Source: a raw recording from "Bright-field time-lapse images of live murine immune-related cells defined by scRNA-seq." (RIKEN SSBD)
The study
The depositors filmed single live mouse cells without labels, then isolated each with an automated cell picker and assigned its type by single-cell RNA sequencing. One set covers three lines (T cell, leukemia, hematopoietic progenitor), apparently imaged as a mixture (inferred from the file name); another covers primary blood CD4+ T, CD8+ T and B cells.

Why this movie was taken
It is one of many single-cell recordings collected to pair bright-field appearance with sequencing-defined type, and was not chosen for any event. The centred cell was assigned to the leukemia line. No treatment, stimulus or control is recorded; medium, temperature and substrate are unknown. Greyscale transmitted light, Nikon Ti2-E, 20x objective, one focal plane; brightness is optical contrast that depends on focus, not a reporter. 30 frames, 1 min apart, 0 to 29 min. The field is 32 x 32 µm, enlarged 4x to 0.08 µm per pixel, with fixed contrast and no frames dropped or averaged. The crop appears re-centred on the cell in each frame (inferred), so travel across the dish cannot be read. No internal structure is labelled.

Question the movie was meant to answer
What do the outline, size and internal texture of this cell look like over 29 min, and do they change?

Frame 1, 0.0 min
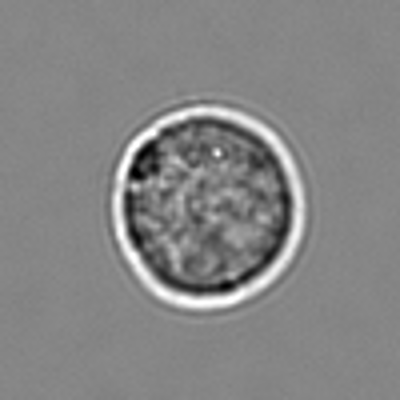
This is a single mouse cell of a leukemia line, a blood-derived cell that normally grows in suspension and divides without the restraints that limit its healthy counterparts. In such cells, a contractile actin cortex under the plasma membrane and the balance of water and ions across it generally set shape and volume, while a large nucleus fills much of the interior and mitochondria, vesicles and granules crowd the rest. Nothing is added to perturb the cell, so the recording asks how steady its outline, size and internal texture are over half an hour before sequencing.

At the start the cell is rounded and roughly 14 µm across, with a smooth, unbroken edge and no blebs, protrusions or cleavage furrow. That fits an intact membrane under even cortical tension and a cell that is not spreading or crawling, though one image cannot prove viability. Its interior is densely granular, and no nuclear boundary can be traced, so interphase and early mitosis cannot be told apart. A small, highly refractile spot is probably a lipid droplet or granule. A dark cluster pressed against one side of the cortex, where the outline flattens slightly, could be vesicles or a local membrane fold; later frames may show whether it persists.

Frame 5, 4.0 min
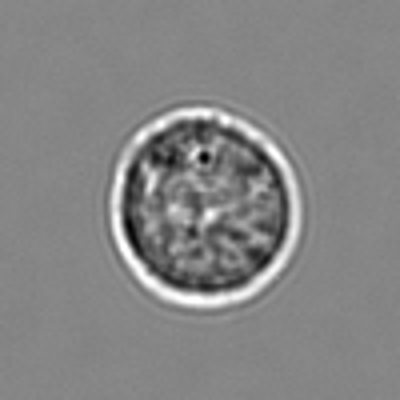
The cell holds its volume and rounded shape while its contents keep rearranging. The outline stays about 14 µm across with only slight local flattening, so tension in the cortex and water balance appear steady. Inside, the granular pattern is redrawn so completely within each minute that one frame hardly predicts the next. Organelles are probably being jostled by motor proteins and cytoskeletal forces as well as by diffusion, but slight rolling of a loosely attached cell, or a focus shift, would also bring new structures into the plane.

The dark cluster stays on the same half of the cell, which argues against a large turn in the image plane. By 3 min, however, it has loosened, lies about 2 µm farther from the cortex and has swung some 25° around the cell centre, and by 4 min it is partly back. That makes a group of vesicles or granules likelier than the membrane fold suggested earlier. The refractile spot is lost by 2 min, and a dark body, faint at 3 min and compact with a bright rim at 4, stands about 1 µm from its old position. This could be the same granule at a different depth, since contrast inverts through focus, or a different one.

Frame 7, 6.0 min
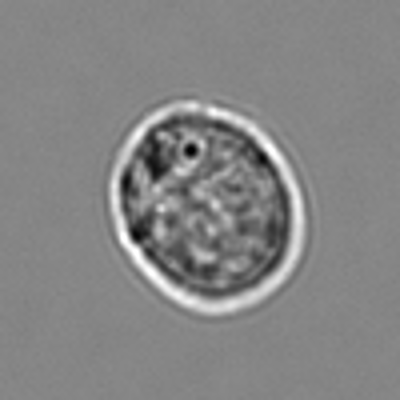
The cell gives up its near-round shape, so tension in its cortex has probably become uneven. It is still almost circular at 5 min, but by 6 min it is an oval, about 1 µm longer and slightly narrower, with two opposite flanks flattened and the ends drawn out. Stronger actomyosin pull around the flanks, or a weaker cortex at the ends, would do this without a large volume change. A slightly non-spherical cell tipping over could look similar. The flattening is shallow and forms no furrow, so it is not evidence of division.

The dark, bright-rimmed body persists in all three frames, most likely as one granule or droplet. It shifts about 1 µm around the cell, and the darker cluster shifts the same way, so the two stay about 3 µm apart. A shared shift suggests a small turn of the cell or its contents rather than transport of one body toward the other. Both now lie toward one end, while finer texture fills much of the rest, perhaps over an off-centre nucleus, though no boundary is clear. The cluster is compact and close to the cortex again, so its earlier loosening no longer argues strongly against a membrane fold.

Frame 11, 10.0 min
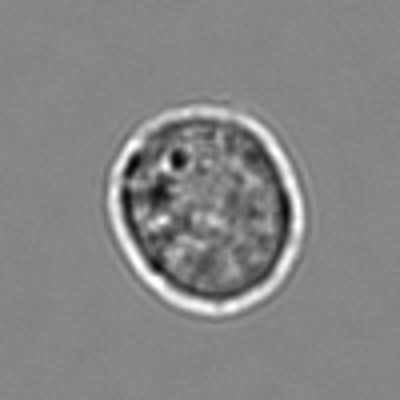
The cell's contents turn together by a small amount, while the oval outline keeps its orientation. The bright-rimmed granule, the dark cluster and the dark patches near the cortex on both flanks all shift the same way around the cell centre, roughly 15 to 30° over these minutes. A common drift like this suggests bulk rotation of the cytoplasm or slow rolling of a loosely attached cell, rather than each organelle being carried separately by motors. A rigidly spinning oval should have turned its long axis too, so the cortex is probably also yielding and reshaping. At 8 min one end is briefly broader, then the smoother oval returns, again with no furrow or bleb and no clear volume change.

From 8 min the fine granular pattern also steadies, so that much of it can now be recognised from one minute to the next. Motors and diffusion would hardly slow so abruptly, so the earlier redrawing probably owed much to rocking or depth changes of a cell that now sits more firmly. By 9 min the cluster has separated into a patch at the cortex and a looser group about 2 µm deeper, which again favours several vesicles or granules over one membrane fold.

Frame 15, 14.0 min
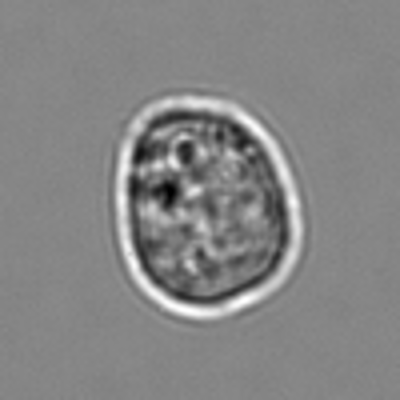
The cell is becoming mildly polarised in shape, and the turn of its contents has reversed. From 11 to 13 min it lengthens into an egg about 1 µm longer than at 10 min, narrowing at the end that holds the granule and dark cluster. The flank beside that end flattens sharply at 13 min and partly rounds out by 14 min, while a shallower flattening appears near the broad end. Such local, reversible changes suggest shifting actomyosin tension around the cortex. The projected area rises by about 5%, roughly half of which an elongating cell lying flat would show at constant volume, so marked swelling is unlikely. In other leukocytes, elongation can precede crawling, but there is no clear protrusion here.

After 11 min the granule and cluster drift back by roughly 10°, and now the long axis and the fine texture turn the same way with them. That fits slow rocking of the whole cell better than streaming of cytoplasm inside a fixed cortex. The granule's ring is about 2.4 µm across and its dark core is paler than before, which could mean a swelling vacuole or a droplet shifting in depth. A second ringed body stands under the flattened flank at 13 min only. It is probably a vesicle passing through focus, as small dark spots lie there before and after.

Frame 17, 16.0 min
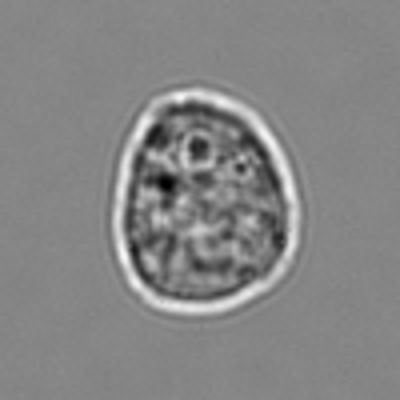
The cell strengthens its mild polarity without a clear change in volume. Its overall length and width are nearly unchanged, and the outline is much the same until 15 min. By 16 min the flank beside the dark cluster has straightened and slants inward, making the granule-bearing end narrower. Stronger actomyosin tension around that end, which would push cytoplasm toward the broad end, could do this, but so could tilting of an egg-shaped cell. The shallow flattening near the broad end persists as a slight dent on one side only, so it is not a furrow.

The granule, the dark cluster and the patch at the cortex keep shifting around the cell centre in the reversed direction, by roughly 5 to 15°, and the long axis turns by a similar amount. The back-turn therefore continues and carries the outline with it, as a slow turn of the whole cell would. The granule's bright rim becomes a complete ring about 2.6 µm across. This still fits either a vacuole or a droplet changing depth. A smaller ringed body, probably a vesicle, now lies on the opposite flank of the same end.

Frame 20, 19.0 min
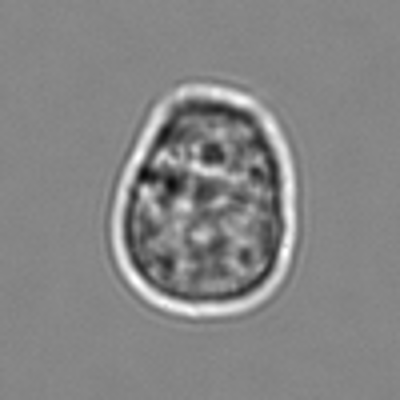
The cell becomes more polarised by reshaping its cortex, again with little sign of a volume change. The dent near the broad end fills in by 17 to 18 min, and that end becomes smoothly rounded. Meanwhile the flank beside the dark cluster slants further inward and is almost straight by 19 min, and the opposite flank straightens too. Length grows by only about 0.5 µm, leaving a blunt, narrower cap over the granule. Uneven actomyosin tension probably drives this; without spreading or a clear protrusion, it is not evidence of crawling, and the shallow narrowing is not a division furrow.

The dark rim beneath the cap membrane thickens by 17 min to about 1.5 to 2 µm, nearly twice its width around the broad end. It could be an organelle-poor, actin-rich cortex, although a differently sloped edge would also broaden it. The granule and the smaller ringed body shift about 1 µm toward the opposite flank with the cap, but the cluster does not follow the same turn, which favours local deformation over further bulk rotation. By 19 min the granule's ring has opened into an arc that joins a bright band across the cell. This weakens the swelling-vacuole reading; the band could be a nuclear edge or packed organelles. The cluster splits again, with one part at the cortex.

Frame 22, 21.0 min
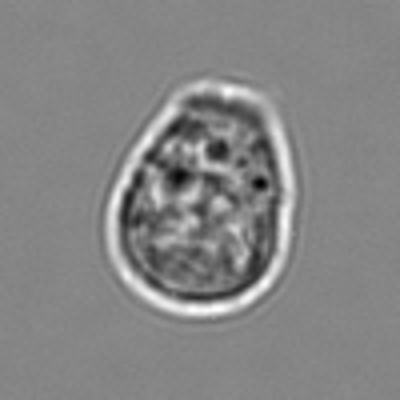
The cell sharpens its polarity, and its cortex still seems to do this without a clear change in volume. The flank beside the dark cluster becomes a long slant, and by 20 min the cap meets the opposite flank at a distinct shoulder. By 21 min the cell is pear-shaped, while overall length and width grow by less than 0.5 µm. The darker, organelle-poor crescent beneath the cap membrane persists at about 1.4 µm thick but looks paler. An actin-rich zone that excludes organelles, as at the front of other leukocytes, remains possible, but the outline there has also softened, so the cap may be lifting out of focus. A front is not the only reading: lysosomes gather at the rear, or uropod, of migrating T cells [PMC13503823] and dendritic cells [PMC8184920], and this is the end that holds the dark bodies. The cap barely advances, so crawling is not shown.

The granule, the cluster and the small body on the opposite flank shift by about 10 to 15° the same way around the cell, and the long axis leans with them, suggesting a small turn of the whole cell. That small body, ringed at 19 min and indistinct at 20, is now compact and very dark, probably the same vesicle changing depth. The arc below the granule persists, so it is more than momentary texture, but a nuclear edge remains unproven.

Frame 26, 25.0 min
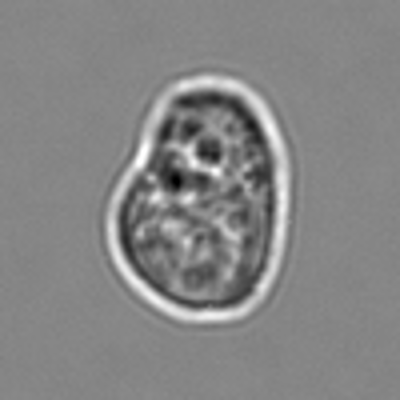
The cell now bends inward on one side, so cortical tension has probably become concentrated there. The flank beside the dark cluster is still nearly straight at 22 min, turns concave at 23 and holds a distinct but shallow notch, about 0.5 µm deep, at 24 to 25. Meanwhile the cap fills out into a rounded lobe, and the cell lengthens by about 1 µm while narrowing slightly. Local actomyosin contraction pushing cytoplasm into the cap would fit, without requiring a volume change. In other leukocytes such constrictions accompany amoeboid movement, but crawling remains unproven. The opposite flank stays smooth and no chromosomes are discernible, so cytokinesis is not supported. The broad end's angular corner at 22 min is transient.

The crescent persists while the cap edge sharpens again, weakening the earlier suggestion that the cap was lifting out of focus. The granule's ring closes at 22 to 23 min, then reopens to an arc, so the arc is probably at least partly this body's rim rather than a nuclear edge. From 23 min a second dark body stands in the cap, between the granule and the slanted flank, so more organelles now occupy this end. The granule and cluster swing back by about 10° after 22 to 23 min, so the cell is still rocking. The opposite flank's vesicle fades by 24 min.

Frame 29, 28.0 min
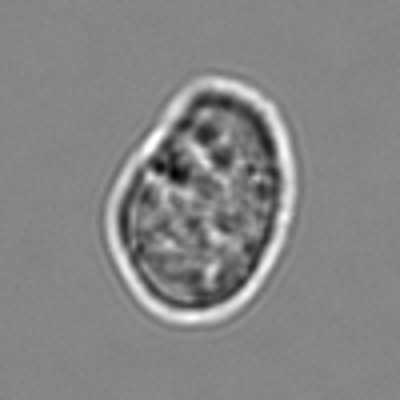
The cell is relaxing its one-sided constriction, so the tension concentrated there has probably eased or spread along the cortex. The notch beside the dark cluster still indents the flank at 26 min, then opens within about a minute and becomes a long, almost straight slant by 27 to 28. The opposite flank dips slightly at 26 min and then smooths, while the cap narrows and leans toward that side, with a shoulder below its tip. The cell's length barely changes, arguing against a large volume change. Such reversal fits shifting actomyosin contraction and weakens any reading of the notch as an early division furrow. Tilting could contribute, since the granule, cluster and long axis turn together by about 10 to 15°, and the cap still shows no sustained advance.

The cluster stays at this flank as the notch opens, resolving into two dark bodies by 28 min, which further favours vesicles or granules over a membrane fold. The second dark body in the cap becomes as distinct as the granule and lies close beside it. The organelle-poor crescent persists and extends along the opposite side of the cap. The granule's bright arc shrinks to a short band between these two bodies while its dark core remains, so the rim probably reflects depth more than vacuole swelling.

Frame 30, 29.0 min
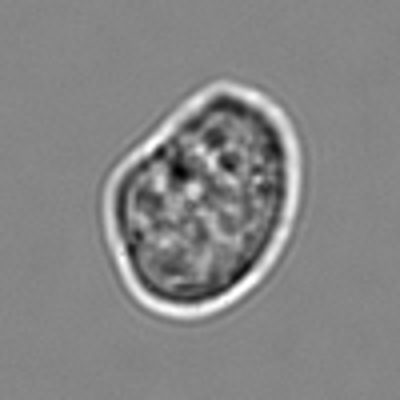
The cell is still changing shape, probably as tension shifts around its cortex, and it ends the recording asymmetric. Over this minute the slanted flank beside the dark cluster becomes longer and flatter, meeting the cap at an angular tip and the broad end at a rounded shoulder. The cell shortens by about 0.5 µm and widens by a similar amount, so redistribution of cytoplasm under uneven actomyosin tension still fits better than swelling or shrinkage. Part of the change is a turn, because the long axis and the granule rotate together by about 10°, so tilting remains possible.

The cluster's deeper body hardly moves, while its cortical partner shifts about 1 µm along the flank toward the cap, as expected for separate organelles, one carried with the cortex. The dark bodies under the cap shift away from the slant. The organelle-poor crescent persists beneath the tip and opposite flank.

Over 29 min, this cell changed from nearly round to a lopsided pear, rocking one way and then back as it did so. Its granular contents were redrawn every minute at first but from about 8 min rearranged more slowly. Neither division nor blebbing was seen, and crawling cannot be judged in the re-centred crop.

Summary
This leukemia cell is a suspension cell whose shape probably reflects a balance between contractile cortex and internal pressure, with organelles packed inside. It was nearly round, about 14 µm across, until 5 min, then became oval at 6 min. Its contents turned together by about 30° until 10 to 11 min, then turned back by 35 to 50° by 22 min, this time with the long axis; a slowly rocking cell would do this. From 11 min it became egg-shaped, narrowing toward the end holding a granule and a dark cluster. By 21 min it was pear-shaped. A notch about 0.5 µm deep formed beside the cluster at 23 to 26 min, when the cell was about 18 µm long, then opened into a slant by 27 to 28 min; the cell was still lopsided at 29. Shifting actomyosin tension is the likeliest driver, with tilting as the alternative. Projected area rose by about 15%, of which lengthening at constant volume could give roughly 10%, so large swelling is unlikely, but one plane cannot measure volume. No division or blebbing was seen.

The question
The movie answers partly. The outline clearly changes: it is smooth and round at 0 min, oval at 10, egg-shaped at 16, notched at 25 and angular at 29. Size changes mainly as lengthening, from about 14 to 18 µm, while width falls by about 1 µm, from 13.5 to 12.5; any true volume change is unresolved. The texture remains densely granular. Its fine pattern is redrawn every minute until about 8 min, but afterwards much of it carries over from one minute to the next and is lost only over about 4 min. A few dark bodies can be followed for most of the movie. How much of the redrawing is organelle movement rather than rolling or focus cannot be separated, though the abrupt steadying suggests that rocking or depth changes contributed early. The nucleus was never clearly outlined, and travel cannot be read. One cell cannot show whether this behaviour is typical of its line; three other leukemia-line recordings from the set show ruffles or thin processes, which this cell lacks.

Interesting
First, the notch formed on one flank and opened within minutes. It could be local myosin contraction, as in amoeboid leukocytes. The reversal is clear, the cause only moderately likely. Imaging myosin and F-actin in z-stacks, with and without a myosin inhibitor, would test it.

Second, an organelle-poor crescent lay beneath the cap membrane from about 17 min to the end. It may be an actin-rich zone, or partly an edge effect. The dark bodies gather at the same end, as lysosomes do at the rear of migrating dendritic cells [PMC8184920] and T cells [PMC13503823]. In another leukemia-line cell of the set, dark bodies sit in a narrow tail opposite a ruffling front. The cap may therefore be a rear rather than a front, with low confidence. Some leukemia cells, such as chronic lymphocytic leukemia cells, polarise without a stimulus [PMC7010256]. Uncropped tracking with actin and centrosome markers could decide.

Third, one granule, followed from 3 to 4 min, had a bright ring that widened from about 1.7 µm to 3 µm by 19 min while its core paled, and the ring later shrank to a band. A depth change is likelier than a swelling vacuole, with moderate confidence. Focus stacks with lipid-droplet and lysosome dyes would distinguish them.

